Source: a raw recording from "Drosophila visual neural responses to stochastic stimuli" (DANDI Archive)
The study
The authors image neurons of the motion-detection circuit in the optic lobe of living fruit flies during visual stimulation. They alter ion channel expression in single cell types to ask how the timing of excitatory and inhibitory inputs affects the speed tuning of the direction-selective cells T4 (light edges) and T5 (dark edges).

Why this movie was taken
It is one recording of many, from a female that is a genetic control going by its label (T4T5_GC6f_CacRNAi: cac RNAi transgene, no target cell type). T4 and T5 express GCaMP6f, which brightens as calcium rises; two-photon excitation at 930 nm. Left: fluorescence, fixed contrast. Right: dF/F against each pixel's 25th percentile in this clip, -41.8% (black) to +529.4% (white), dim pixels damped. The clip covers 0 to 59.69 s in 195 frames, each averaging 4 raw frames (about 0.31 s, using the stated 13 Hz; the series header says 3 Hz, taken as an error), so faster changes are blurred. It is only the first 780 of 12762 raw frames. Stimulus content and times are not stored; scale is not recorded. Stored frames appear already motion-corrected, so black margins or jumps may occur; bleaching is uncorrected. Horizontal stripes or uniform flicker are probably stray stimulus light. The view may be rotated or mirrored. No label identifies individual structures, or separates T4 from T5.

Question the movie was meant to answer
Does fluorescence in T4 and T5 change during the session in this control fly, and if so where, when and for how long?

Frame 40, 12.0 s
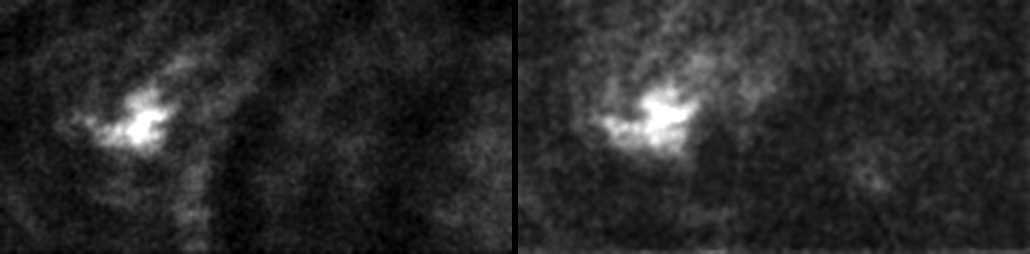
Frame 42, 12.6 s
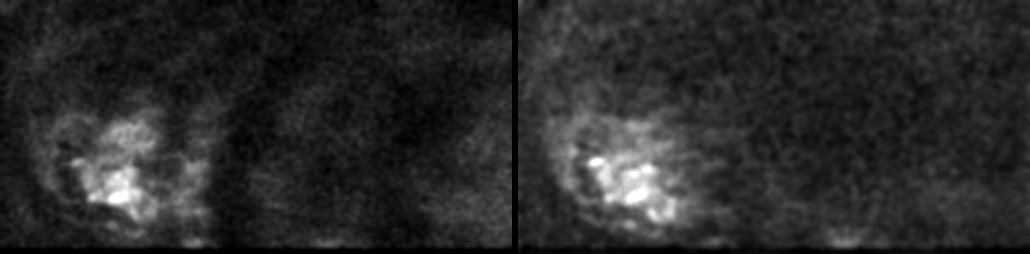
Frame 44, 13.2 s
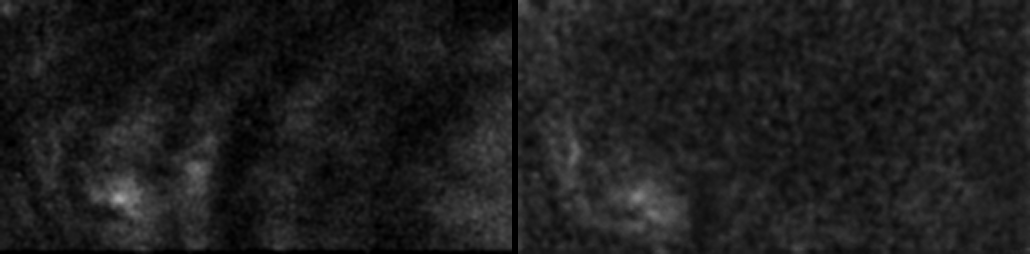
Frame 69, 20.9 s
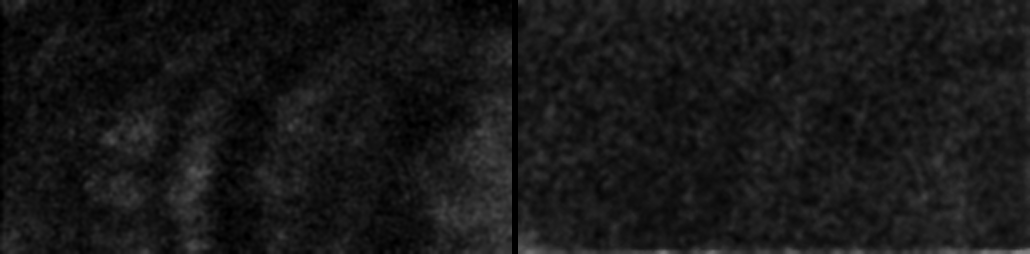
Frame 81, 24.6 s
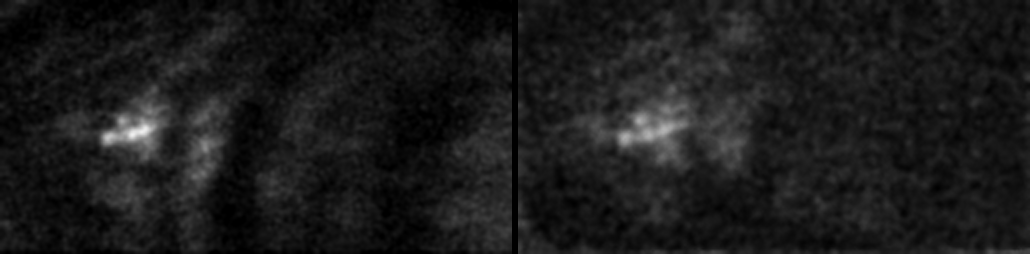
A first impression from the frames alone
Two adjacent layers share one map but swap dominance when the sweep reverses. Seen: in the first two sweeps activity runs from the far end to the lower end and the outer layer is stronger. In the third and fourth it runs the other way and the inner band is stronger. The weaker layer still carries a front at the same position each time. Known: T4/T5 axons sort into four lobula plate layers by direction, with opposite directions in adjacent layers. Inference: these are two opponent layers. The unexplained part is the weaker front, which could be a true non-preferred response, passing axons or out-of-focus light.

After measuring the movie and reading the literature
Neighbouring motion layers swap when edges reverse
In six of six fly recordings, two neighbouring layers of motion-sensing nerve endings preferred opposite sweeps, so the brighter layer swapped when the sweep reversed; in the first recording the dimmer layer also showed a weaker wave, whose cause is not settled.

Limits first. The cause of the weak front was not tested: that needs raw 13 Hz frames, repeats, the stimulus log and single-cell labelling. My earlier claim of a separate weak peak in most rows is withdrawn, because a similar row test also passes in quiet windows.

T4 and T5 terminals with one preferred direction share a lobula plate layer, and adjacent layers can prefer opposite directions. The movie shows this. Along two adjacent bands, four fronts cross the field, two down and two up, with band-to-band front times correlated at 0.96-0.98. The outer band dominates in both downward sweeps and the inner in both upward ones: 4 of 4. Stray light suggests a light then a dark edge in each direction.

In all five other flies, layers defined from light-edge sweeps predict which layer is stronger in the dark-edge sweeps: 12 of 12 layers with the main movie. Agreement by pixel is uneven, down to 63% in one layer. The direction pairing (0.64-0.79) exceeds the polarity control (-0.24 to 0.34) in 6 of 6 movies. Reversal of travel was clear by rank score in only 3 of 5 others.

The weaker front was retested with averages locked to the dominant front. It is timed to that front in 4 of 4 sweeps, well above quiet windows and a mirrored path. It stands above the gap between layers in 3 of 4; in sweep 1 it does not, so blur remains possible there. Its ratio to the dominant layer is 0.19, 0.54, 0.33 and 0.44, so it is not one fixed fraction. Selectivity of about 0.8 in PMC5582866 predicts about 0.11, less than seen. In other flies the ratio runs from about 0 to 0.78, and only two had enough rows to test travel: 7 of 8 sweeps matched, against 3 of 16 quiet traces. I put weak null-direction activity at about 50%, passing axons or mixing at 30%, scattered light at 15%.

One feature does not fit a single moving edge. Before sweep 1 the inner band is the stronger, with a patch drifting up; before sweep 3 the outer band is, with a patch drifting down. Each drift follows that band's preference, hinting at a second image motion such as a reflection; this is speculation.

Averaging four raw frames hides lag and can make the fronts look simultaneous, and smoothing mixes layers, but neither makes dominance swap.

The source paper could not be opened. PMC8769539 already shows retinotopic, oppositely tuned adjacent layers with edges and null responses, so nothing is new in kind.

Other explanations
1. Passing axons of the favoured cells, or terminals of both layers mixed in one pixel or in depth (about 30% as main source). For: near-zero lag, same position, lit neurites. Against: nothing decisive; path anatomy is unlabelled. Needs sparse labelling.
2. Scattered or out-of-focus light from the dominant layer (about 15%). For: in S1 the weak layer (274) is no higher than the gap (305), and signal just beyond the dominant layer on its outer side is similar (255). Against: own peak in S2-S4; in S3 the signal beyond the dominant layer is only 73 against 525 in the weak layer. Outer-side signal of 181 (S2) and 200 (S4) is not a clean control, as other neurites or layers lie there.
3. Edges oblique to the layers' preferred axes, so both layers are partly driven (can coexist; about 10%). For: broad diagonal tuning in PMC8769539. Untestable without the stimulus.
4. Polarity rather than direction drives the swap (under 3%). Against: same dominant layer for both polarities; control pairing lower in 6 of 6.
5. Motion-correction or splicing (under 2%). Against: small shifts, continuous fronts, same event order in the other flies.

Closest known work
Nearest: PMC8769539 (Henning 2022; opened, passages): GCaMP6f in T4/T5 terminals, ON and OFF edges, retinotopic layers, adjacent layers with opposite tuning, null responses entering a selectivity index. Left as new: nothing in kind; only single-trial view of two fronts at once.
PMC5582866 (Haag 2017; opened, passages): uniform preferred direction per layer; (PD-ND)/(PD+ND) about 0.8 for gratings and for ON and OFF edges. Same small non-preferred remainder; differs in being averaged.
PMC5047565 (opened, passages): gratings in four directions activate specific sublayers; no edges or weak front.
PMC13211874 (opened, passages): T4/T5 null-direction responses quantified and raised by C2/C3 block.
PMC10522332 (opened, passages): ROI typing by edges. PMC6797552 (not opened, abstract): second optic chiasm. Maisak 2013 is recalled, not opened.

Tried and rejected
Withdrawn: row counts above 4 SD for a separate weak peak, because the row test also passes in quiet windows; replaced by front-locked averages with quiet and mirrored-line controls. Layer lag: under half a frame, sign changes, not interpretable. Equal-distance scatter control: clean only in S3. Dark-versus-light difference in the weak front: 2 of 5 other flies. Rank-based travel score: undefined in the main movie's layer A S1 and in small maps. A pixel pairing S1-S4 against S2-S3 (0.27-0.76) is also a direction pairing, so it is not a control. In rec_15982719 frames 63-76 were dropped for motion.
Not run: raw 13 Hz lag, full 12762-frame repeats, a measured scatter model, single-cell separation; these data were not available here.
Processing: 4-frame averaging (0.31 s) blurs lag and could make the two fronts look simultaneous; 2x enlargement and smoothing can raise the inter-layer minimum and mix layers; the 25th-percentile baseline cannot create a swap; the 60 s excerpt gives one trial per sweep. None can produce opposite dominance in opposite sweeps.

